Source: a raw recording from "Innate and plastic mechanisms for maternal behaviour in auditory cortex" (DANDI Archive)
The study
Isolated mouse pups emit ultrasonic distress calls, and virgin females can learn to retrieve them while co-housed with a mother and litter. The authors image calcium in excitatory or inhibitory neurons of female auditory cortex during tones, pup calls and altered calls, asking how much call sensitivity is innate and how experience and oxytocin shape it.

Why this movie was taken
It is one of many recordings across naive and experienced females, cell types and sounds. This is a pup-experienced (co-housed) C57BL/6 virgin, left auditory cortex in vivo, two-photon imaging of inhibitory neurons. One grey panel; a cell brightens as calcium rises with firing. The indicator is not named. Pitch-shifted versions of a pup call were played; the session label suggests call 71b, listed as a prototype, shifted by 3, 6 and 9 semitones (our reading). Sound times are not stored, so changes cannot be tied to a sound. The clip covers 58.62 s, 230 frames at about 3.9 per second, from raw frames 296-529 of 980. A 5-frame (1.3 s) running mean blurs fast changes; fine flicker is photon noise. Contrast is fixed; motion and bleaching are uncorrected, so tissue movement may mimic brightness changes. Scale is not recorded, orientation is uncertain, and the clip may be uneventful.

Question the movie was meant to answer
Do inhibitory neurons in an experienced female change their calcium signal during a session of pitch-shifted pup calls, and if so which cells and when?

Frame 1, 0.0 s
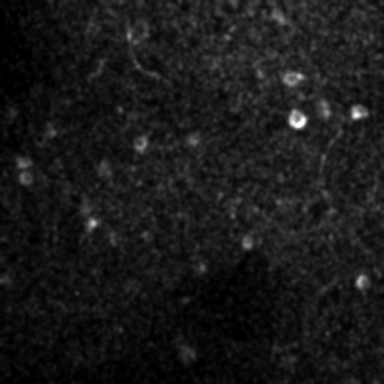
The inhibitory neurons of auditory cortex, filmed here in a co-housed virgin female, restrain and time the firing of the excitatory cells around them. In cortex generally they make up about a fifth of neurons, which fits the sparse labelled somata, with unlabelled excitatory cells presumably filling much of the dim space between. Sound reaches them through thalamic and local excitatory synapses; spikes open voltage-gated calcium channels, and the indicator brightens within a fraction of a second, then fades more slowly as calcium is cleared. Several somata appear as rings, because the indicator fills the cytoplasm and is largely kept out of the nucleus, and a few thin neurites, probably dendrites, cross the plane. The unlabelled patch in the lower tissue is probably the shadow of a surface vessel.

The recording asks whether these cells respond as a pup call is shifted in pitch, and so how broadly inhibition in an experienced female covers call variants.

At this moment a small cluster carries most of the signal: one ring-shaped soma is brightest, with two bright neighbours, while most others are faint. One frame cannot separate ongoing firing from high indicator expression or better focus, so this is only the reference against which changes can be judged.

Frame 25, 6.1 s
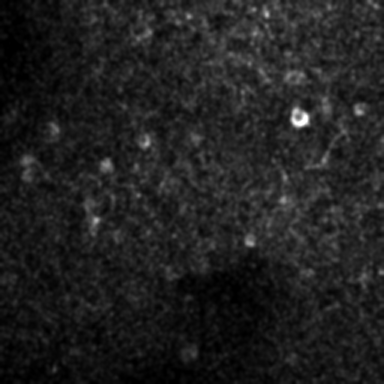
The fine processes of the labelled inhibitory neurons start to brighten together here, just after the tissue slides sideways. From about 3.5 s the somata shift together by a fraction of a cell width, as breathing, brain pulsation or a movement by the animal could cause, and depth may change slightly with it: a curved process far from the cluster is lost. Then, from about 5.9 s, the neuropil brightens across the field, and bent neurites below the bright cluster sharpen. One of them follows a process already faintly visible at 0 s, so rising calcium in a dendrite is as good an explanation as better focus.

The two bright neighbours of the brightest cell dim, mainly after 3 s, and the compact cell across the vessel shadow nearly vanishes, while a cell on the opposite side of the field becomes brighter. Calcium decay after earlier firing could cause the dimming, and movement could add to it. The brightest cell stays bright throughout, consistent with sustained high calcium or simply strong expression. Nothing yet links these changes to a sound.

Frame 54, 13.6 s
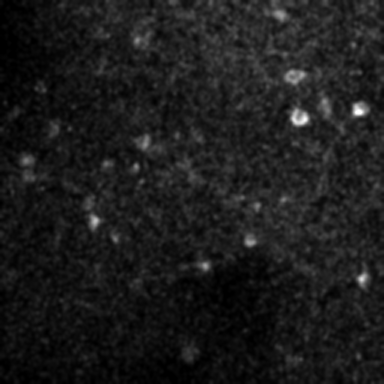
Labelled processes across the cortex probably carry a brief, shared rise in calcium that peaks near 6.9 s and is nearly over by 8.4 s. The dark outlines of unlabelled cell bodies persist through it, so the plane has not simply moved into other tissue. An elongated soma beside the brightest cell lights up at the same time, together with processes from both ends; the bent neurite seen at 6.1 s appears to be its dendrite, suggesting a bipolar-like shape, common among VIP interneurons, though its subtype is unknown. The soma opposite the cluster that had been brightening peaks with them. Shared synaptic input, followed by firing in a few cells, could produce this.

A small body between the cluster and the vessel shadow, with a thin process, flares after the neuropil has fallen, from about 8.2 s to 11 s, and fades by 12.5 s. It could be a calcium transient from a burst, but the tissue slides repeatedly from 8 to 12 s and a second, smaller neuropil rise comes near 10.2 s, so movement and activity are hard to separate there.

The two dimmed neighbours and the compact cell across the shadow then recover together, while the opposite soma dims; a settling plane or renewed firing could do this. The brightest cell dips as the small body flares, then recovers. No sound times are stored to compare with these changes.

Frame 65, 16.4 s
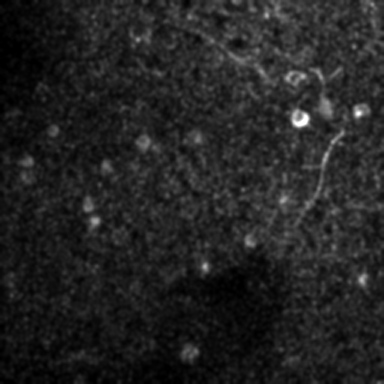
The elongated cell beside the brightest soma is probably receiving strong input and perhaps firing, as part of a second field-wide rise in calcium. Its soma fades by about 14.6 s and returns faintly from 15.4 s. From 15.9 s it brightens, along with a forked process above and a long, side-branched one below, probably its dendrites. The lower dendrite runs where a faint process was visible before, so it is gaining signal in place. A second long neurite and the neuropil over the whole field rise with it, which points to shared input rather than one cell acting alone.

This rise starts about 10 s after the one near 6 s, and the same cell took part in both. Two events are too few to call a rhythm. Sideways movement earlier in the interval has nearly stopped as the rise begins, so movement is a weaker explanation than before, though a small depth change could still contribute. Arousal could also recruit such a cell: movement is reported to activate VIP interneurons in auditory cortex too (PMC6751373), but its subtype here is a guess. The brightest cell changes little.

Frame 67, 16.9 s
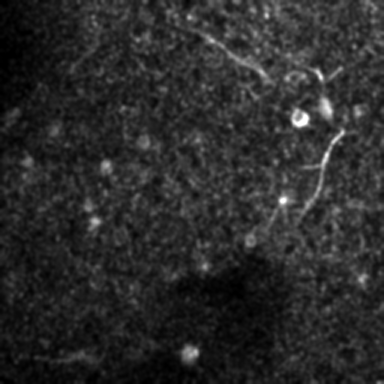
The shared calcium rise reaches its peak, and it now involves several somata as well as the neuropil. The elongated cell's soma and dendrites brighten further by 16.9 s, separate neurites brighten in distant tissue, and the small body near the vessel shadow flares with its thin process. A dim round soma past the shadow, away from the cluster, doubles its signal without moving. Tissue movement is slight over these steps, and the dark outlines of unlabelled cells are still in place, so a common burst of input explains this better than a large change of depth.

Not every cell joins. The right-hand neighbour fades sharply, the upper ring-shaped cell thins, and the compact cell across the shadow does not rise. Some inhibitory neurons could be suppressed by others while the network is driven; VIP cells, for instance, are known to inhibit other interneurons. A small depth change could also dim them.

The small body flared after the neuropil had fallen in the first episode and rises with it here, so its timing is not fixed. The brightest cell remains nearly steady. The cause of the shared rise is not visible in these frames.

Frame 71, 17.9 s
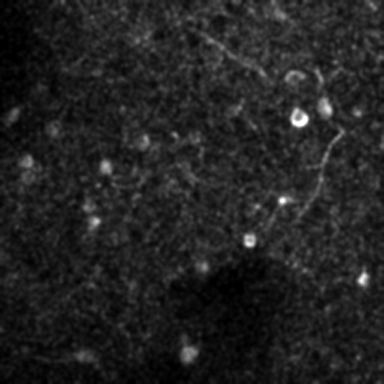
The shared calcium rise is ending in the fine processes while other cells come up behind it. The elongated cell's forked and side-branched dendrites fade over the second, with the separate long neurite and the surrounding neuropil, yet its soma dims only a little. Calcium usually clears faster from thin dendrites than from a soma, and because all the fine processes fall together, the end of a common input is a natural reading; a small return in depth could add to it.

The small ring-shaped cell at the edge of the vessel shadow more than doubles its signal, mostly after 17.4 s, while keeping its position and outline, and the compact cell across the shadow rises with it. Both lag the neuropil peak by about a second, as later recruitment through the local circuit could produce, although averaging hides their true onsets. The small body with the thin process stays bright as the dendrites fade. The upper ring-shaped cell regains some of its outline. The brightest cell remains nearly steady.

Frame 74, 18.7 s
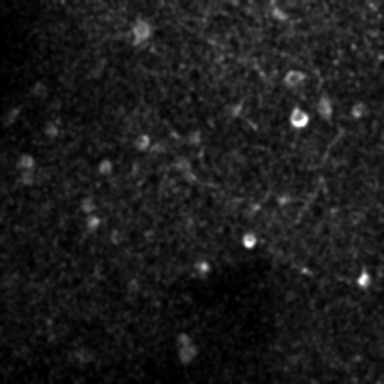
The cortex returns toward its quieter state, with the fine processes dark again and a few somata still bright. The elongated cell's dendrites, the separate long neurite, and the small body with its thin process fade further, as calcium would when the shared input ends. The small cell at the vessel shadow stays high and another soma along that edge brightens, so calcium in these cells outlasts the neuropil rise. The compact cell across the shadow is at its strongest near 18.4 s. The small cell's ring looks more like a crescent, so a slight change of focus may be mixed in.

A large ring-shaped soma with short, stubby processes also emerges far from the bright cluster, faint at 18.2 s and clear by 18.7 s. It could be firing, or a small depth change could bring it into view; nothing here separates these. The dim round soma past the shadow fades while a second body becomes clearer beside it, and the upper cell and right-hand neighbour regain some of their outlines. The brightest cell stays nearly steady.

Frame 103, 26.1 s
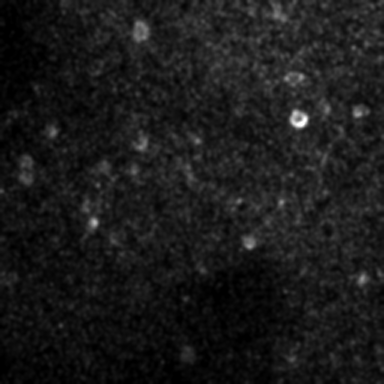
The two neighbours of the brightest cell probably fire here, while the neuropil around them is quiet. The upper ring-shaped cell brightens sharply between 20.0 and 21.2 s, peaks near 21.8 s and rises again more weakly near 24 s. The right-hand neighbour climbs over several seconds to a peak near 24 s, and both are dim again by 26.1 s. The tissue is unusually still over these seconds, the dark outlines of unlabelled cells hold, and the large ring-shaped soma stays in view, so focus alone explains the rises poorly. Shared excitatory input, with calcium then being cleared, could produce such overlapping rises. Both cells had dimmed during the shared rise near 17 s, so this may also be a rebound after suppression.

The small cell at the vessel shadow stays bright to 20.0 s, then dims in place by 22.5 s, as the compact cell across the shadow also fades; calcium decay fits both. The brightest cell barely changes. These rises come several seconds after the last neuropil event, and without sound times they cannot be tied to a call.

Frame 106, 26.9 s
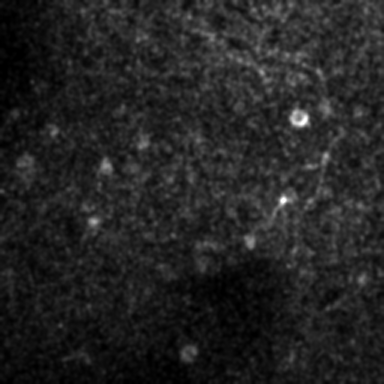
A third field-wide calcium rise begins, about 10 s after the second. The neuropil brightens from about 26.4 s, the side-branched dendrite below the brightest cell fills in with it, and the upper processes and the long neurite follow. The small body with the thin process flares at 26.6-26.9 s, and the dim round soma past the shadow regains its ring. Rises starting near 5.9, 16.1 and 26.4 s are evenly spaced at about 10.2 s. Neuropil signals recur at the same interval in another session from this mouse and in another pup-experienced animal, so something scheduled, most likely the sound, is probably driving them. Sound times are not stored, so this remains an inference.

The elongated soma is still faint while its dendrites brighten, as dendritic synaptic input arriving before any firing would look. The large ring-shaped soma is almost lost and the two neighbours fade further. Some sideways movement accompanies this onset, so depth may contribute, and sound can itself trigger small body movements in mice (PMC13326863).

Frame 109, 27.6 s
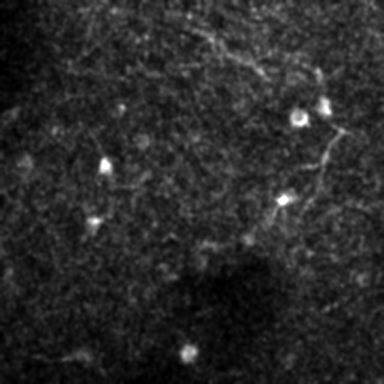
The elongated cell now joins its dendrites as the shared calcium rise reaches its peak: its soma stays faint to 27.1 s, then brightens sharply by 27.4 s, while the side-branched dendrite extends up toward it. Spikes spreading back from the soma would not be expected to brighten dendrites first, so dendritic input followed by firing is a good reading; a plane reaching the dendrites before the soma could give the same order.

A triangular soma on the opposite side of the field brightens more than twofold over the same steps, as does the dim round soma past the vessel shadow, which keeps its position and size. The small body gains a broader bright core. The neuropil peaks at 27.4-27.6 s along with them. Shared input, probably sound-driven or through the arousal that sound causes, could raise calcium in all of these at once, and the brightest cell's unchanged ring argues against a large shift. The right-hand neighbour nearly disappears, as it did near 17 s, through suppression or a small change of depth. The same elongated cell, triangular soma, small body and round soma rose in the second episode, which favours a repeatable set of responders.

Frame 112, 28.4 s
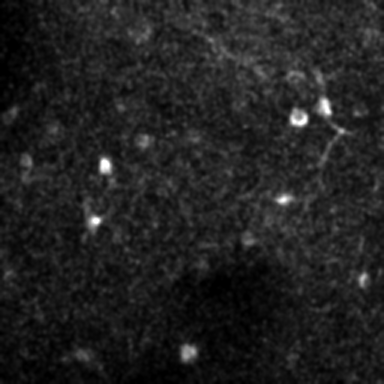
The shared calcium rise decays through the fine processes first, leaving the somata bright. The elongated cell's far dendrite and side branch fade while its soma stays high and the short segment joining the two becomes clearer, strengthening the view that they are one cell. Dendrites rising before the soma and falling before it suit brief synaptic input with slower clearance from the cell body. A sloping arbor scanned by a moving plane would give the same order, so the two cannot be fully separated, but the long neurite, the neuropil and the small body's processes fall at the same time, as a common response ending would make them.

The compact cell across the shadow, far below the elongated cell, now brightens steadily and a thin process appears above it. It also rose about a second behind the neuropil peak near 17 s, so a late response is plausible, although focus may contribute. The triangular soma stays bright as it rounds, and sustained calcium there is likely. The upper ring-shaped cell's arc begins to return, and the brightest cell is steady.

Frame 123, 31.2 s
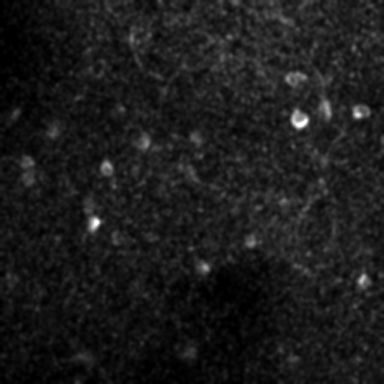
The response fades cell by cell while the tissue slips, so both calcium and focus change here. Near 29 s the tissue shifts sideways and the brightest cell itself dims by about a fifth, then recovers; over the same seconds the elongated soma broadens, so its shape change is probably partly focus. From 30.2 s its profile narrows and it loses more than half its signal by 31.2 s, with faint upper and lower processes still visible. Falling calcium fits this, unless the plane has reached only the cell's edge.

One soma opposite the cluster keeps rising after the neuropil has fallen, to a peak near 29.7 s, while the triangular soma beside it dims by more than half. They sit in the same tissue, so their different timing is hard to blame on focus alone and suggests that inhibitory cells outlast the shared input by different amounts. The round soma past the shadow fades.

The right-hand neighbour brightens mainly from 30.7 s and the upper cell regains its ring. Both also recovered several seconds after the second neuropil rise, which would suit delayed firing or rebound, though a returning plane remains possible.

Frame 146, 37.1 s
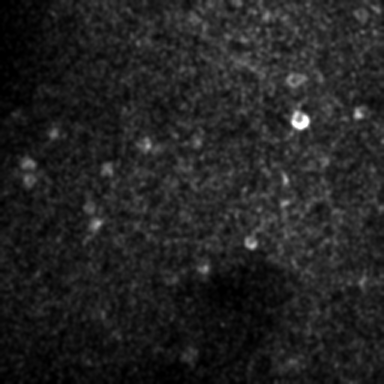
The cells settle into a quiet stretch, and then a fourth shared calcium rise begins on the same schedule as the others. The elongated cell fades in place and is lost by about 35 s, the compact cell across the shadow shrinks to a faint sliver, and the bright soma opposite the cluster dims early; calcium decay is a likely cause, although small depth changes may add to it, as a ring-shaped soma appears near the field edge from 36.1 s. The right-hand neighbour is strong to about 33 s and then dims, while the upper cell keeps a full ring.

From about 36.5 s the neuropil brightens, roughly 10 s after the third rise began. The small cell at the vessel shadow regains a crisp ring, a short process appears below the cluster, and the brightest cell gains a thicker, brighter rim. The elongated cell's soma and the round soma past the shadow, which joined the previous two rises, stay dark. Shared input is therefore reaching a different set of cells this time; a different call variant could do that, but this is a guess.

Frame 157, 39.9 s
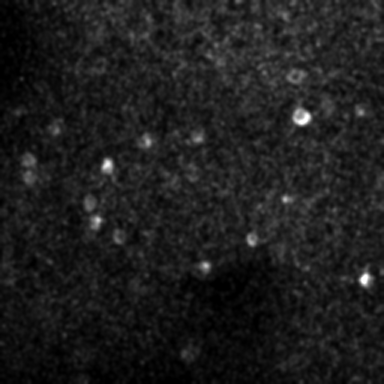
The brightest cell probably takes part in the shared calcium rise: its rim peaks with the neuropil at 37.6 s, about 40% above its earlier level, and falls back with it. In the three earlier rises it changed much less. The small cell at the vessel shadow peaks at nearly the same time and then dims, and the long neurite near the upper ring-shaped cell brightens and fades with the neuropil.

The compact cell across the shadow, where only a faint process lay at 37.1 s, is now the strongest firing candidate outside the cluster. It brightens steeply between 37.6 and 38.1 s together with processes leaving it, peaks near 39 s and is still bright at 39.9 s while its processes fade. It again lags the neuropil by about a second, as it did near 17 and 28 s.

The tissue slides between about 38 and 39.6 s, so the later changes are less certain: opposite the cluster one soma brightens from 38.9 s, a ring-shaped soma emerges below, and a third loses its thin process. Firing and depth could both contribute there. With the neuropil again rising about 10 s after the last time, a sound response is plausible, though its call cannot be named.

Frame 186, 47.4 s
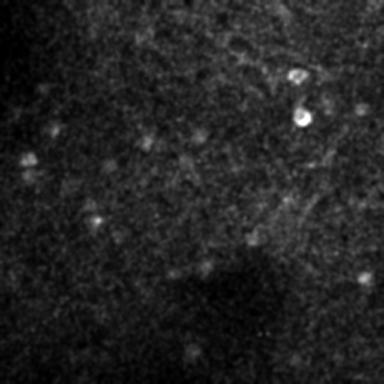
The neuropil shows a slow, uneven swell from about 43 to 46 s and then a fifth brisk rise from about 46.8 s, again about 10 s after the last. The swell is off that schedule, so spontaneous activity, arousal or movement probably adds to whatever drives the regular rises. By 47.4 s the elongated cell's side-branched dendrite and separate neurites have brightened, while its soma, visible at 46.1 s, is faint. Dendrite before soma repeats the order of the third rise and fits dendritic input ahead of firing, though sideways movement near 47 s leaves room for focus.

The upper ring-shaped cell gains signal gradually from about 44.8 s and is near its strongest from 46.8 s, so a calcium rise in it is plausible before the regular event arrives.

The compact cell across the shadow and a soma on the shadow's edge dim by 41.2 s, recover by 43.5 s and weaken by 47.4 s; shared input or movement could pair them. A soma at the field margin appears by 43.5 s, weakens, peaks at 46.1 s and fades, while the bright soma opposite the cluster dims. The brightest cell remains strong.

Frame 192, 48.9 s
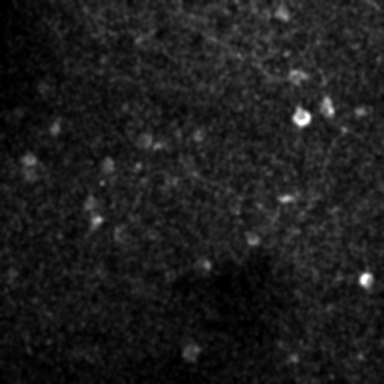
The elongated cell again lights up from dendrite to soma during the shared rise, as it did in the third one. The side-branched dendrite comes first, the soma brightens from 47.9 s, an upper process appears by 48.4 s, and the side branch then fades while the part nearer the soma lasts longer. Dendritic input followed by firing explains this order, and the neuropil's peak near 47.6 s and fall by 48.9 s keep time with the dendrite rather than the soma. Sideways movement is present at this onset, so a plane crossing a sloping arbor could still contribute.

The small body flares from 47.6 s with its thin process and falls by 48.9 s. The compact cell across the shadow brightens steeply from about 48.1 s and stays bright, once more about a second behind the neuropil. The round soma past the shadow responds only weakly this time. The upper ring-shaped cell dims and loses part of its ring, and the right-hand neighbour is dim too, as in earlier rises. The brightest cell stays strong. The five rises so far begin at nearly equal intervals of about 10.2 s, which favours a response to repeated sound over chance movement.

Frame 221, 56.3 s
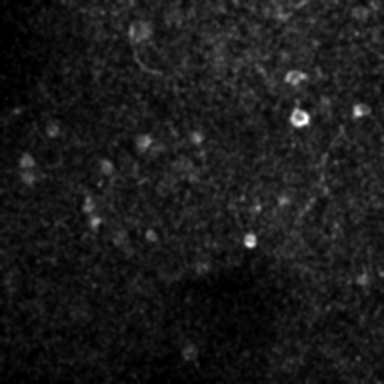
The upper ring-shaped cell and the right-hand neighbour probably fire together here, since their signals rise steeply between 50.2 and 51.5 s and then fall over several seconds, as slower calcium clearance would produce. The upper cell's ring is already visible, though dim, at 50.2 s and keeps much the same shape as it brightens and fades. The tissue drifts only slowly, so focus explains this poorly. A smaller neuropil rise and a ring-shaped soma at the field margin come up near 51.5-52 s, so shared input is likely. The pair rose with a similar delay, about three seconds after the neuropil peak, in the second cycle, and after being dim during the rise itself; delayed input or rebound after suppression could explain that.

The elongated soma is almost gone by 51.5 s, its lower dendrite is faintly visible at 56.3 s, and a large soma with a curved process emerges far from the cluster, so small depth changes remain possible. The compact cell across the shadow drops sharply by 50.2 s as calcium decay would allow.

The small cell at the shadow brightens in place from about 54.5 s as the pair dims; after the 17 s event it rose before them, so no simple repeated drift sets the order. The brightest cell stays strong.

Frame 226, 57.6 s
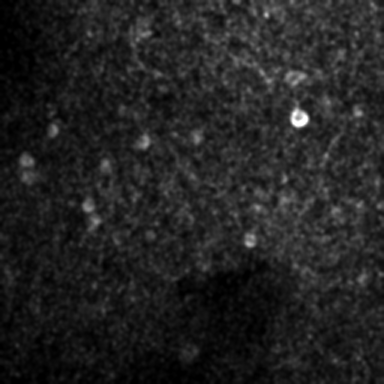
The brightest cell and the surrounding neuropil share a sixth rise in calcium, about 10 s after the fifth began. From about 57.1 s the neuropil brightens across much of the field while the brightest cell's rim thickens and brightens, as near 37 s. Neuropil signal pools many fine labelled processes, and the tissue hardly moves sideways at this onset, so a wave of shared input explains both better than a jump to other tissue. Its place in the regular series again points to the sound, or to arousal that the sound evokes.

The elongated soma and the round soma past the shadow stay dark, as they did near 37 s, so this rise resembles the fourth more than the second or third. The right-hand neighbour drops mainly after 56.8 s, as it has in most earlier rises, through suppression or decay. The small cell at the shadow dims, whereas it brightened near 37 s, so the two events are not identical. The large soma with the curved process fades late, the long neurite near the upper ring-shaped cell emerges, and one small soma opposite the cluster sharpens; calcium or small depth changes could do this.

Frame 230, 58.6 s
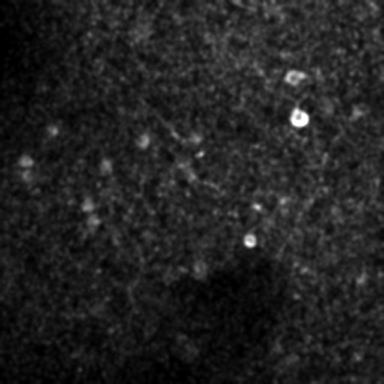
The brightest cell probably holds raised calcium as the shared rise passes its peak. Its rim and the neuropil are both strongest near 58.1 s, about a third above the earlier level in the cell, and by 58.6 s the neuropil has begun to fall while the rim is almost unchanged. Calcium usually clears more slowly from a soma than from fine processes, which could explain the lag. A faint fork on the stalk leaving its soma from about 58.1 s may be calcium in that process or a small change of focus.

The small cell at the vessel shadow brightens in place from 58.1 s, and the upper ring-shaped cell strengthens modestly; the small cell also rose late in the second event, so delayed firing is plausible. A branched process emerges in mid-field and a soma appears at the shadow's edge, while the large distant soma stays faint, so depth may still be changing a little.

The clip thus ends with six field-wide rises about 10.2 s apart, joined by different inhibitory cells, and with separate firing candidates between them. Their regularity makes a sound response likely, but without sound times neither the sound nor the pitch shift can be assigned.

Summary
Auditory cortical inhibitory neurons restrain and time nearby excitatory cells. Synaptic input makes them spike, calcium enters, and the indicator brightens, then fades as calcium is cleared.

In this movie the labelled neuropil brightens across the field six times, with peaks near 6.9, 17, 27.5, 37.6, 47.6 and 58.1 s. The rises begin 10.2-10.4 s apart and last about two seconds. They do not need a shift of the tissue: three begin with little sideways movement, the dark outlines of unlabelled cells persist, and the elongated cell's dendrite, faintly visible between events, brightens in place. The same 10.2 s spacing appears in a second session from this mouse and in another pup-experienced animal; in a naive female hearing tones, the main rises fall at multiples of about 5.1 s. A scheduled stimulus, or arousal evoked by it, is therefore the likely driver.

Different somata join different rises. The elongated cell and triangular soma join the first three strongly; the small body joins the second, third and fifth, and the round soma past the shadow chiefly the second and third. The brightest cell rises clearly only in the fourth and sixth. The upper ring-shaped cell and right-hand neighbour dim in most rises and brighten between them, at 20-25 s and 50.2-52 s. Small movements, mainly at 3-12, 29, 38-39.6 and 47 s, still make some changes uncertain.

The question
Probably yes: inhibitory neurons change their calcium signal, and part of that change recurs every 10.2 s, as a response to repeated sound would. The best evidence is the neuropil and dendrite signal in all six rises. Among somata, the elongated cell (6.9, 17, 27.5 and 48.5 s), triangular soma (6.9, 17 and 28 s) and round soma past the shadow (17 and 28 s) are good candidates. The brightest cell (37.6 and 58 s) and the compact cell across the shadow, which lags by about a second (18.4, 38.9 and 49 s), are others. The neighbours' rises at 20-25 and 50.2-52 s are also probably firing, but fall between the shared rises. Sound times are not stored, so no change can be tied to a particular call or pitch shift, and the movie cannot show whether experience matters.

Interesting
1. The regular neuropil rise may be the pup call reaching the inhibitory network. Confidence is moderate to high for a scheduled driver, lower for a purely auditory one, because sounds also trigger small movements in mice (PMC13326863). Stimulus timestamps, silent trials, whisker and pupil video, and depth tracking would separate sound, arousal and movement.

2. Cells join some rises and skip others, which could reflect tuning to call variants or trial-to-trial variability. Confidence is low with six events. Sorting all trials of the session by pitch shift, with depth-corrected traces, would test this.

3. The right-hand neighbour falls during all six rises, and it and the upper cell peak together about four to seven seconds after two of them. Suppression by other interneurons followed by rebound or delayed input could do this; confidence is low to moderate, since small depth changes could dim them. Trial averages and paired patch recordings would test it.

4. The elongated cell has dendrites leaving both ends and brightens from dendrite to soma. VIP neurons in mouse auditory cortex are often bipolar (PMC4460767), so it may be one. Confidence is moderate for the shape but low for subtype; a z-stack and VIP staining of the same cell would test this.

